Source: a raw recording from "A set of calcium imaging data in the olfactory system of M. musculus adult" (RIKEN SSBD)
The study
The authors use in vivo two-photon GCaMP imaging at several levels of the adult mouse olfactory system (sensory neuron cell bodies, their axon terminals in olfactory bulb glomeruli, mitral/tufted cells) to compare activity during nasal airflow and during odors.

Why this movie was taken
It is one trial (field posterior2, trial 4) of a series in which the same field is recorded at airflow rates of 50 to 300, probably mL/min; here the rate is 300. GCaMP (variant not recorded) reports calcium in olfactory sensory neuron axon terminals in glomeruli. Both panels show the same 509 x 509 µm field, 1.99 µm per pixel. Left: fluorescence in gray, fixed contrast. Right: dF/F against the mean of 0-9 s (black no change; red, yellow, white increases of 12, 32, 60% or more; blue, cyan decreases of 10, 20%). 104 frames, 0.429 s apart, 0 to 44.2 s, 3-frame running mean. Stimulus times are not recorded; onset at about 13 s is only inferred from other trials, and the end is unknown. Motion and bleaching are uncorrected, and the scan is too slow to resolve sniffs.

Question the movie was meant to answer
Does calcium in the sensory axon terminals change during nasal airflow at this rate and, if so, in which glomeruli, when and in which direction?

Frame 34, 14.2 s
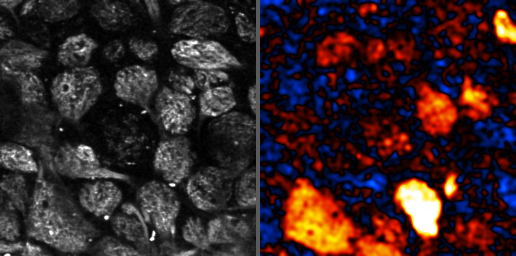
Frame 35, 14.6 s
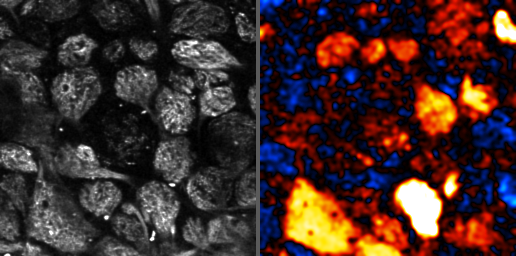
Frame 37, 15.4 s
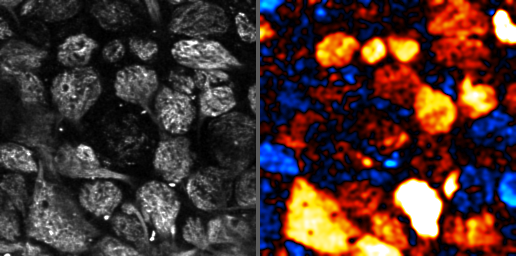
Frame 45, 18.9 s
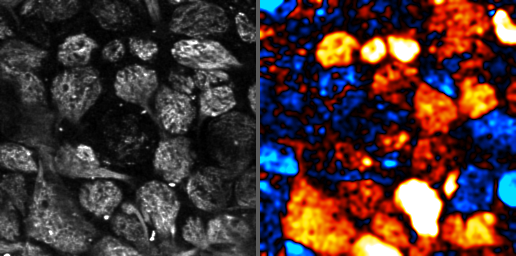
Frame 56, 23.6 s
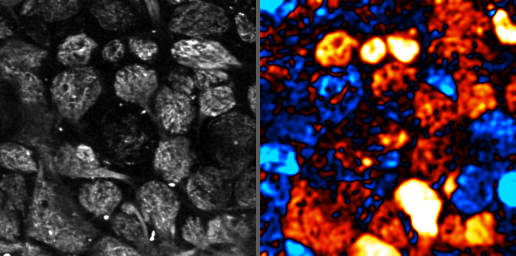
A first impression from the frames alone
Two small sites of opposite sign follow the response period and may be separate structures rather than a movement pair. Seen: a compact site beside the process rises from about 14.2 s, reaches about the map's upper limit at its centre from about 16 to 23 s, and shrinks at 24.5-25.7 s. The site of the bright dash falls from about 14.6 s, reaches the 20% limit by 15.4-16.3 s, and is mostly released by 26-27 s. The earlier note treated them as a pair. Their separation is far larger than the measured shift of about 0.15 µm, so sliding of one bright object should not produce both. Inference: the rising site could be a very small glomerulus, an axon fascicle or a labelled cell of unusual sensitivity, and the falling dash a tonically active axon bundle or bouton cluster. A small axial movement locked to airflow could still change each one independently, because compact bright objects are very focus-sensitive.

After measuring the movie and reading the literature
Opposite airflow responses in two neighbouring small structures
In one imaged field of a mouse's smell centre, a thin bright fibre dimmed during nasal airflow in 6 of 6 trials while a spot about 46 micrometres away brightened throughout the response in the 5 stronger-airflow trials and only briefly in the weakest, so they look like separate structures, although a small focus change is not ruled out.

What is missing comes first: no z-stack, no trial without airflow and no second animal were available, so the cause is untested and everything below concerns one field.

Sensory axons from the nose end in glomeruli, and many respond to moving air alone. In this trial whole glomeruli already divide into excited and suppressed ones. The first reader picked two much smaller sites of opposite sign and suggested they were separate structures.

The observation holds. Both are visible objects about 46 µm apart. The left spot brightens and the right dash loses about half its brightness between 15 and 24 s. The dash dims in place, with little change of position or width, in 6 of 6 trials.

It repeats. The dash falls in 6 of 6 movies, by 28-50%. The spot rises throughout the response in 5 of 5 movies at rates 200-300, but only briefly in the one movie at rate 50, where the dash still stays down. That difference argues that these are two things. It rests on one trial.

Sideways motion explains 2% or less. Focus is harder. The dash's resting brightness varies with the plane and drifts after the response, nearly doubling in one trial. A control I first relied on, a speck that stayed constant in one trial, proved to be clipped and is withdrawn. In the four trials where it was not clipped, it changed by 4-15% against 28-50% for the dash. Only 0-9 of about 250 bright specks per trial fall as far as the dash. A regression on plane differences did not produce the fall, but it failed one of its own checks. I leave focus at about 20%.

The dash is probably part of a fibre. In the 200 trial a curved thread is visible and dims along its length; in the 300 trials its outer part is patchy. Outside the response, two points on the thread fluctuate with the dash (r 0.46-0.48, 12 of 12 segments), at or above the top of 224 similarly spaced spot pairs for the farther one. Three other points follow only weakly, and the dash's two halves recover at different times. One axon or small fascicle is therefore about even odds. The spot may be a tuft or the edge of an out-of-plane excited glomerulus. Tonic activity in the dash, and its suppression by airflow, are inferences.

The record has no paper, and the likely source, Iwata et al. 2017, could not be read. The nearest paper I opened, PMC13116878, covers tonic activity, airflow responses and inhibited glomeruli at whole-glomerulus scale; mixed glomeruli and axon subgroups in Xenopus are also in print. What remains is a single, well-repeated, fine-scale example of a known kind.

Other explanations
1. Lateral sliding of one object (the earlier 'pair' note): predicts 2% or less in 6 of 6 trials; under 2%.
2. Axial movement changing each thin object on its own. For: dash baseline varies 2.5-fold between trials, a small shift accompanies the response, and the dash drifts afterwards. Against: the lateral shift persists while signals reverse; the two sites separate in time at rate 50; among 247-254 unsaturated bright specks per trial only 0-9 fall as much as the dash, and they include suppressed glomeruli. Unchanged profile width is compatible with calcium but does not exclude axial movement of a fibre below the resolution limit. The plane-difference regression predicted -12% to +24% against -28% to -50% observed for the dash, but it fits poorly (R2 0.23-0.60) and in its held-out control missed the 200_2 dash difference (-11% predicted, -61% observed), so it cannot exclude focus. Nearby speck (92,178) as control: clipped in 300_1 and 300_2, so its 0.1% change in 300_1 is void; in the 4 unclipped trials it changed -4% to -15% against -28% to -50% for the dash. About 20% as main cause for the dash, about 5% for the rise.
3. Labelled cell rather than axon: about 15% for the rise (object about 10-14 µm), under 10% for the dash.
4. Rise is the edge of an out-of-plane excited glomerulus: about 35%, compatible with the main reading. Glow from the tailed glomerulus body, which changes about 9%, is unlikely.
5. Blood-flow shadowing: background beside the dash stays at 3.3-4.1 units; under 5%.

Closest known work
Nearest: PMC13116878 (opened passages): cites airflow responses of OSN axons in about 50% of glomeruli (Carey 2009; Iwata 2017), tonic glomerular activity partly driven by airflow, and inhibited glomeruli with graded decreases. Same: tonic baseline and airflow response. Differs: whole glomeruli, and elements of one glomerulus are described as similar.
PMC6265328 (opened passages): functionally mixed glomeruli in 4.8% of OMP+/- and 24.7% of OMP-/- active glomeruli, by odour tuning. Same: unlike axons in one glomerulus. Differs: odours, synaptopHluorin, no airflow.
PMC8270923 (opened passages): Xenopus, two axon subgroups per glomerulus by activity correlation under odour trains; spontaneous correlation not usable there. Differs in species and stimulus.
PMC7335155 (opened passages): odour antagonism in OSNs, not airflow alone. PMC7378796 (opened passages): sniff-locked OSN input; no single-fibre suppression in the passages read.
Left as new: one fine fibre falling beside a rising spot, in one field.

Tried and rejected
Speck (92,178) as a fixed-focus control in 300_1: withdrawn, 25% of its pixel values were clipped there and 17% in 300_2. Speck (147,147): too noisy, s.d. 8-25%. Plane-difference regression: weak and failed a control, not used as proof. Linking (136,155) to the dash: no shared fluctuation. Rise against dash fluctuations: r 0.12, positive in 7 of 12, p 0.034 by circular shift, so a weak shared component cannot be excluded. Colour decoding of saturated white: dropped. Flow-rate curve: only one 50 and one 200 trial opened (limit of five). One script returned no output and was rerun in reduced form without regressing out shift.
Processing: the files are already a 3-frame running mean, smoothed, single-plane and display-scaled. The running mean blurs timing by about 0.4 s, so onset order between the sites is not claimed, and it adds short-lag correlation shared by all pixels (the circular-shift null and spot-pair reference carry it too). Blur cannot make opposite signs 46 µm apart. There is no projection over depth, and the single plane is what leaves focus open.

